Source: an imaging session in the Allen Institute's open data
# When this mouse runs, its eye moves, and cells in the middle depths of V1 change their favourite picture

In this mouse, many neurons of primary visual cortex (V1) had one favourite photograph while the animal sat and another while it ran. That looks like behaviour rewiring a sensory code, but the main cause appears simpler. Almost every time the mouse ran, its eye jumped sideways by roughly 8 degrees and stayed there for the bout. Cells in the middle depths of V1 were sensitive to much smaller shifts than that. Cells 100 µm deeper mostly kept their favourite image and responded more strongly.

The animal's habit thus exposes two things that a cortical column seems to do. Some cells behave as if they report exactly what lies at one place on the retina. Others signal which picture is present and tolerate its displacement.

## The circuit and the experiment

In the textbook circuit, thalamic input arrives mainly in layer 4 of V1, passes to layers 2/3, and converges on layer 5, which sends output to much of the brain. V1 also feeds the neighbouring lateromedial area (LM), where each neuron covers more of the visual field.

Excitatory neurons carrying the calcium indicator GCaMP6f were imaged about 11 times a second in both areas of one 107-day-old male mouse. There were 881 cells, after setting aside 31 that may have been seen twice. V1 supplied 60 cells at 81 µm, 191 at 187 µm, 306 at 273 µm and 78 at 373 µm. These depths probably correspond to the top of layer 2, layer 2/3, the border of layers 3 and 4, and upper layer 5. Here "middle V1" means 187 and 273 µm together. LM supplied 164 upper cells (91 and 197 µm) and 82 deep cells (295 and 369 µm). Activity means calcium transients, which miss many spikes.

The mouse had been trained to lick when a repeating photograph changed, and had seen the same eight photographs in 12 earlier sessions. This was its first passive session, with the water spout withdrawn. For an hour, an image appeared for 250 ms every 750 ms. It changed 353 times, and 177 flashes were omitted. Five minutes of blank screen came before and after, and a repeated film closed the session.

The basic code was sparse, as expected. In V1, 66% of cells distinguished among the images, and in LM 48%. At rest only 1.3% of cells gave a detectable transient to a given repeated flash, yet the population identified the image on 90% of flashes, against a chance level of 12.5%. All measurements below come from this one session; other work is named as such.

## 1. Cells in middle V1 change their favourite image during running

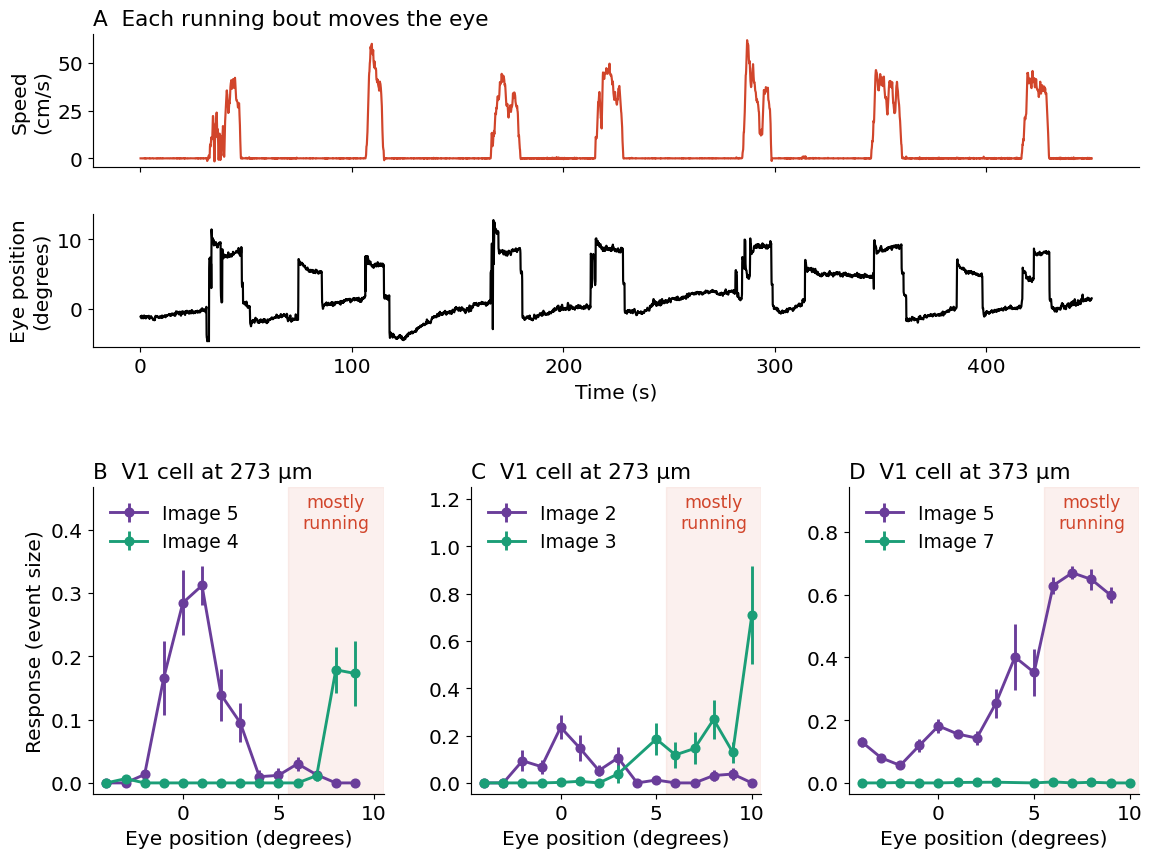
The mouse ran during 23% of flashes, in 60 bouts that typically lasted 13 seconds at about 30 cm/s. In 56 bouts the eye moved horizontally by more than 2 degrees, all in the same direction (panel A). The median running position lay 7.6 degrees from the resting one. At rest the eye also wandered, over about 7 degrees. These angles assume a standard eye and camera geometry, so their scale is approximate.

Of 109 middle V1 cells that were selective in both states, 69 (63%) preferred a different image during running. Some of this is noise, since two sets of trials in the same state disagreed on the favourite about 30% of the time. But a cell's profile across the eight images correlated at 0.75 within a state and at only 0.34 between rest and running. The switch was just as clear without correction for the glow of surrounding tissue.

Panels B and C show two hand-picked examples. The first cell answered one photograph mainly while the eye lay within a window about 3 degrees wide. Some 8 degrees away, it answered a different photograph. A simple change in gain cannot do this, because it would scale all responses together, as in the deep cell of panel D.

## 2. The switch follows the eye more than the legs

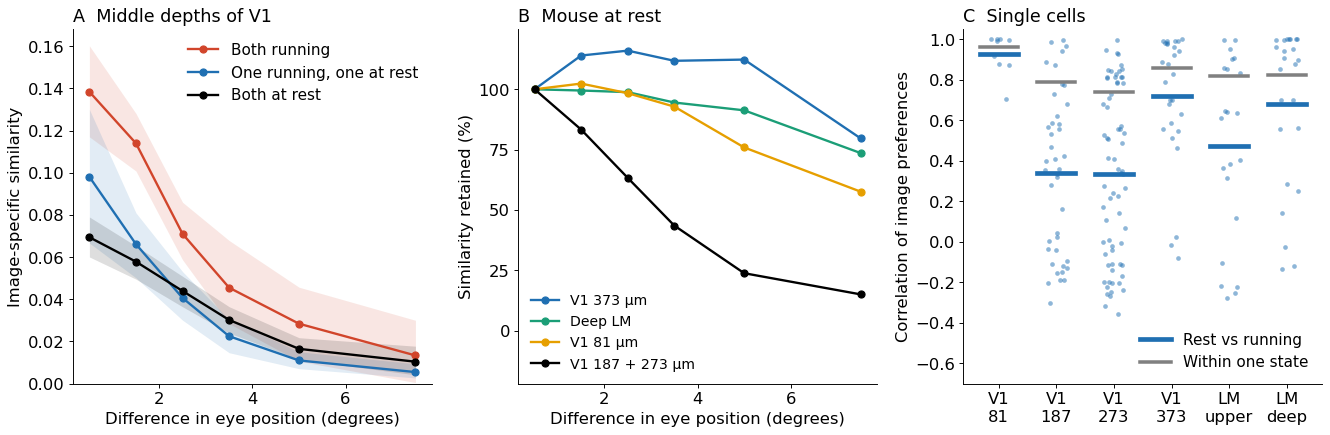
Running and eye position sometimes came apart, and the cells then mostly followed the eye. The activity patterns of middle V1 during running identified the image on 89% of other running flashes. The same patterns identified only 23% of resting flashes with the eye in its usual place. But on 42 flashes, spread over 26 episodes, the mouse sat still with its eye in the running position, and accuracy returned to 79%. A pupil as wide as in running, without the eye shift, left accuracy at 23%.

The reverse also held. On 18 flashes the mouse ran with its eye within 2 degrees of the resting position. Resting patterns identified 16 of them, whereas patterns from the usual running position identified only 3. So few flashes cannot exclude a small effect of running itself on preference.

The dependence on eye position was steep and continuous (panel A). Similarity here means how much more alike two single-flash patterns are when the image is the same than when it differs. At rest it halved when the eye positions differed by about 3 degrees. At 4–6 degrees only 24% remained (95% interval 17–31%), and during running 21%. Seen from the same eye position, a running flash and a resting flash were no less alike than two resting flashes.

Even within rest, eye position affected 122 of 279 selective middle V1 cells (44%). Knowing it doubled the predictable share of their flash-to-flash variance, from 2.6% to 5.1%. Pupil size, sideways brain movement and time in the session gave no such improvement.

The likely mechanism lies in the receptive field. A cell with adjacent light-preferring and dark-preferring zones fires when an edge lines up with them. A shift of a few degrees can spoil that match in one photograph and create it in another. Receptive fields were not mapped here, so a direct eye-position signal to the cortex is not excluded.

## 3. Deep cells largely tolerate the shift, as do a few at the very top of V1

At 373 µm in V1, only 8 of 27 cells selective in both states changed their favourite image, where noise alone changed about a fifth. Their profiles correlated at 0.72 across states, against 0.86 within a state (panel C above). In deep LM, 6 of 24 changed. Upper LM was intermediate, with 9 of 22. Noisier responses in middle V1 do not explain the contrast: among the most reliable cells, 27 of 49 switched there and 3 of 19 at 373 µm.

The same order held without any running (panel B above). An eye displacement of 4–6 degrees caused no detectable loss of similarity at 373 µm, although that estimate is loose, and deep LM retained 91%. The film, seen both at rest and during running, agreed. When eye position differed by more than 6 degrees between repeats, middle V1 retained about 10% of its similarity, deep V1 45% and deep LM 53%.

Tolerance was not indifference. About a third of selective cells at 373 µm varied their response with eye position. But the population's message about image identity survived. Indeed, resting patterns from all 881 cells together still identified 87% of running flashes.

Earlier recordings found larger and less position-sensitive receptive fields in layer 5 of mouse V1 (Niell and Stryker, 2008). Pooling over many precise cells is the classical explanation and would fit here. The surprise is at 81 µm, where none of nine cells switched and profiles correlated at 0.93 across states. The sample is small, but it argues against tolerance simply increasing with depth. In this column, sensitivity to position was strongest in the middle.

## 4. Arousal amplifies deep cells far more than superficial ones

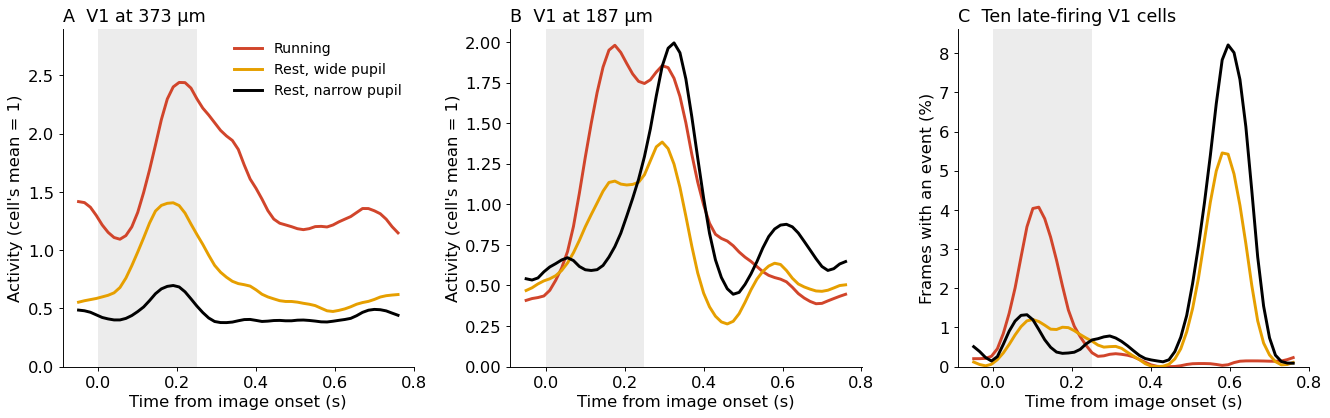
Running is well known to strengthen V1 responses (Niell and Stryker, 2010). Here the effect grew steadily with depth. Activity during running was 1.0, 1.3, 2.0 and 2.6 times its resting level at 81, 187, 273 and 373 µm, with every cell weighted equally. At the deepest level, running excited 64% of cells and suppressed 10%. At the shallowest, it excited 15% and suppressed 25%, although one very active cell there rose enough to double the summed activity. LM showed a milder gradient, with 1.4 times in upper cells and 1.7 in deep ones.

This gradient does not depend on the image sliding across the retina. On a blank screen, running still doubled activity at 373 µm and did not raise it at 81 µm. In the sitting mouse, deep V1 cells were 1.7 times as active when the pupil was in its widest third as in its narrowest (panel A). With eye position held within a narrow range, the ratio was still 1.5. The two upper levels gained nothing overall from a wide pupil.

The presumed output cells therefore largely keep their message and vary its strength with arousal. Stronger neuromodulatory or thalamic drive to deep cells is a plausible cause, but a guess. In other work, running also recruits several classes of inhibitory cell in the upper layers (eLife 2016, PMC5030095), which could cancel extra excitation there.

## 5. In the quiet mouse, upper V1 fires late and then fires again

Arousal changed the timing of upper cells more than their total activity (panel B above). During running, cells at 187 µm peaked about 0.18 s after image onset and again near 0.3 s, just after the image had gone. At rest with a narrow pupil, the early peak nearly vanished. The later one remained, at 0.33 s, after which the cells fell quiet and rose again at 0.61 s. These two late peaks were about 1.5 times larger with a narrow pupil than with a wide one. Cells at 373 µm peaked near 0.2 s in every state.

Ten V1 cells, nine of them at the two upper levels, had a distinct, repeatable burst at about 0.6 s during rest (panel C). Scrambled timing produced at most one such cell. The burst depended on which picture had just disappeared. It followed 8% of resting flashes of the cell's effective image and 1.6% of other flashes. For most of these cells, the effective image was one of the same two photographs.

Running all but abolished the burst, which then appeared on 2 of 1,497 opportunities. It stayed absent when the mouse ran with little eye shift, whereas displacing the eye at rest by a few degrees left it at 5%. The burst seems to be an echo of the last image and not anticipation of the next. It followed even the first flash of a new image, but fewer than 1% of omitted flashes.

The spacing of the two late peaks corresponds to about 3.6 cycles per second. In other work, familiar stimuli evoke a rhythm near 5 Hz in V1, with reduced firing at onset and more on later cycles (Journal of Neuroscience 2021, PMC8018737). The echo may be a relative of that rhythm, perhaps a rebound from inhibition. However, that rhythm weakens but persists during movement, and the first late peak here could be an ordinary response to image offset. With no unfamiliar images shown, a role for learning is untested.

## 6. Adaptation takes one flash, and image responses then hold for the hour

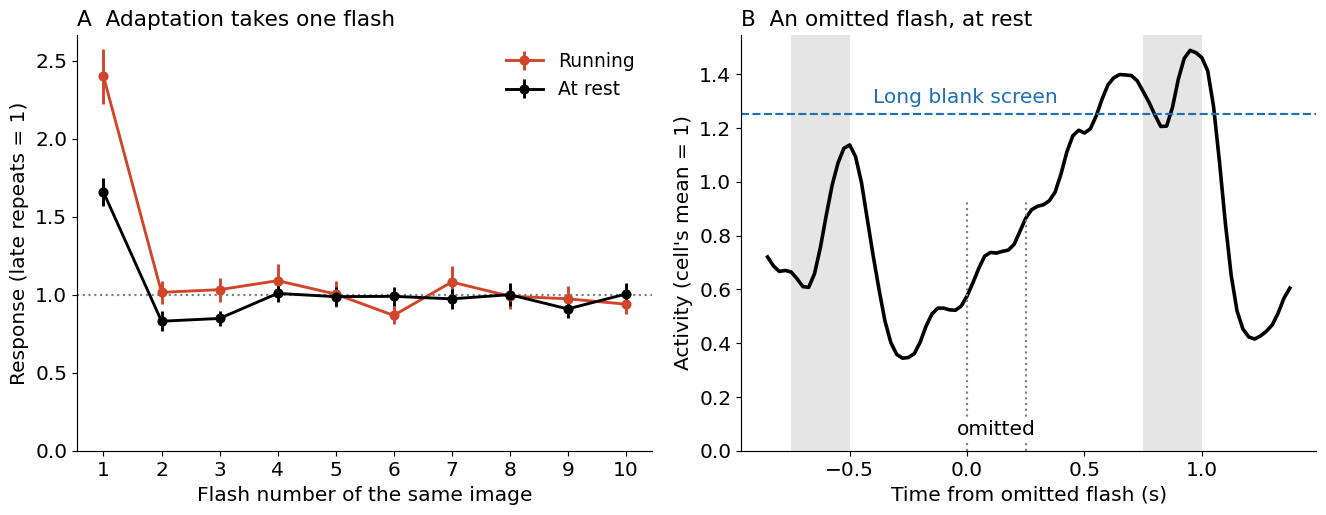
A changed image evoked 1.7 times the response of late repeats at rest and 2.4 times during running, with every cell weighted equally (panel A). In summed activity the two states differed less, at 1.6 and 1.8. No reward was available, and the running mouse slowed by only about 3 cm/s. At rest the enhancement was 1.3 times at 187 µm and 2.4 times at 373 µm. It was gone by the second flash. In the resting mouse the second and third flashes even undershot, at 83% and 85% of the later level.

Depression of recently used synapses could explain the drop. The undershoot may reflect an additional brief suppression left by the large first response.

Image responses changed little over the hour. Resting responses in the last quarter were 1.11 times those in the first (interval 0.96–1.28). Among selective cells, image profiles correlated at 0.57 between the two half-hours, close to the 0.60–0.63 found within each. In middle V1, flashes more than 40 minutes apart retained nearly 90% of the similarity of flashes less than ten minutes apart. An eye movement of 2 or 3 degrees altered the pattern more than 40 minutes did.

## 7. During an omitted flash, resting activity climbs back to its blank-screen level

When a flash was left out at rest, activity climbed to 2.1 times its usual level between flashes (panel B above). This could be mistaken for surprise. But the climb began before the flash was due, showed no distinct step at that moment, and ended near the level seen during minutes of blank screen. On a scale where each cell's average during the image sequence is 1, activity was 0.57 between flashes, 1.21 over the last half second of an omission (peaking at 1.4) and 1.25 on the blank screen.

The 5% of cells most active in omissions were also very active on the blank screen, at 4.1 and 3.3 on the same scale. The population showed no climb in the 40 omissions during running, and V1 at 373 µm showed little or none at rest.

The simplest reading is that, at rest, each flash excites a few cells and holds many others down for about a second. Electrical recordings in this task likewise found an uninterrupted ramp through omissions (Science Advances 2025, PMC12094227). The match to the blank screen is only approximate, because activity without a picture grew during the session. On the blank screen it was about 1.0 before the images and 1.5 afterwards, and the climb in omissions was also higher in the second half-hour.

## 8. Cells are weakly coupled, most of all when they share an image and an eye position

At rest, cells fluctuated almost independently, with a mean pairwise correlation of 0.006 around their average responses. Pairs preferring the same image reached 0.021, and 0.068 in deep V1.

In middle V1, the cells preferring one photograph were not a single team. During that photograph, pairs whose best eye positions lay within half a degree correlated at 0.08. Pairs whose best positions differed by more than 3 degrees were unrelated or slightly opposed, at about −0.02. As the eye drifted, one set of cells handed the image over to another.

Yet accounting for eye position barely changed the overall correlation among cells with the same favourite. Such pairs in middle V1 also stayed weakly coupled on a blank screen, at 0.006 against 0.003 for other pairs. Pairs spanning V1 and LM showed no such excess on the blank screen. This fits the known preferential wiring between similarly tuned neighbours (Ko and colleagues, 2011), although shared input would also do. It contrasts with a preprint on marmoset V1, where eye movements explained nearly all shared variability (PMC13738441). Coarser eye tracking and sparse calcium signals here may account for some of that difference.

## What this column suggests

A favourite image is a fragile property of a middle V1 cell. It holds for an hour, provided the eye returns to the same place. Deeper cells, recorded at the same moments, carry a version of the picture that largely survives the eye's movements and grows with arousal.

Each depth was one field of view in one animal, and the comparisons rest on tens of deep cells. Whether those cells build their tolerance from the precise cells above them remains a hypothesis. Shifting the photographs by a few degrees in a resting mouse would test the central claim: it should reproduce most of the apparent effect of running on image preference in middle V1, while largely sparing the cells below.

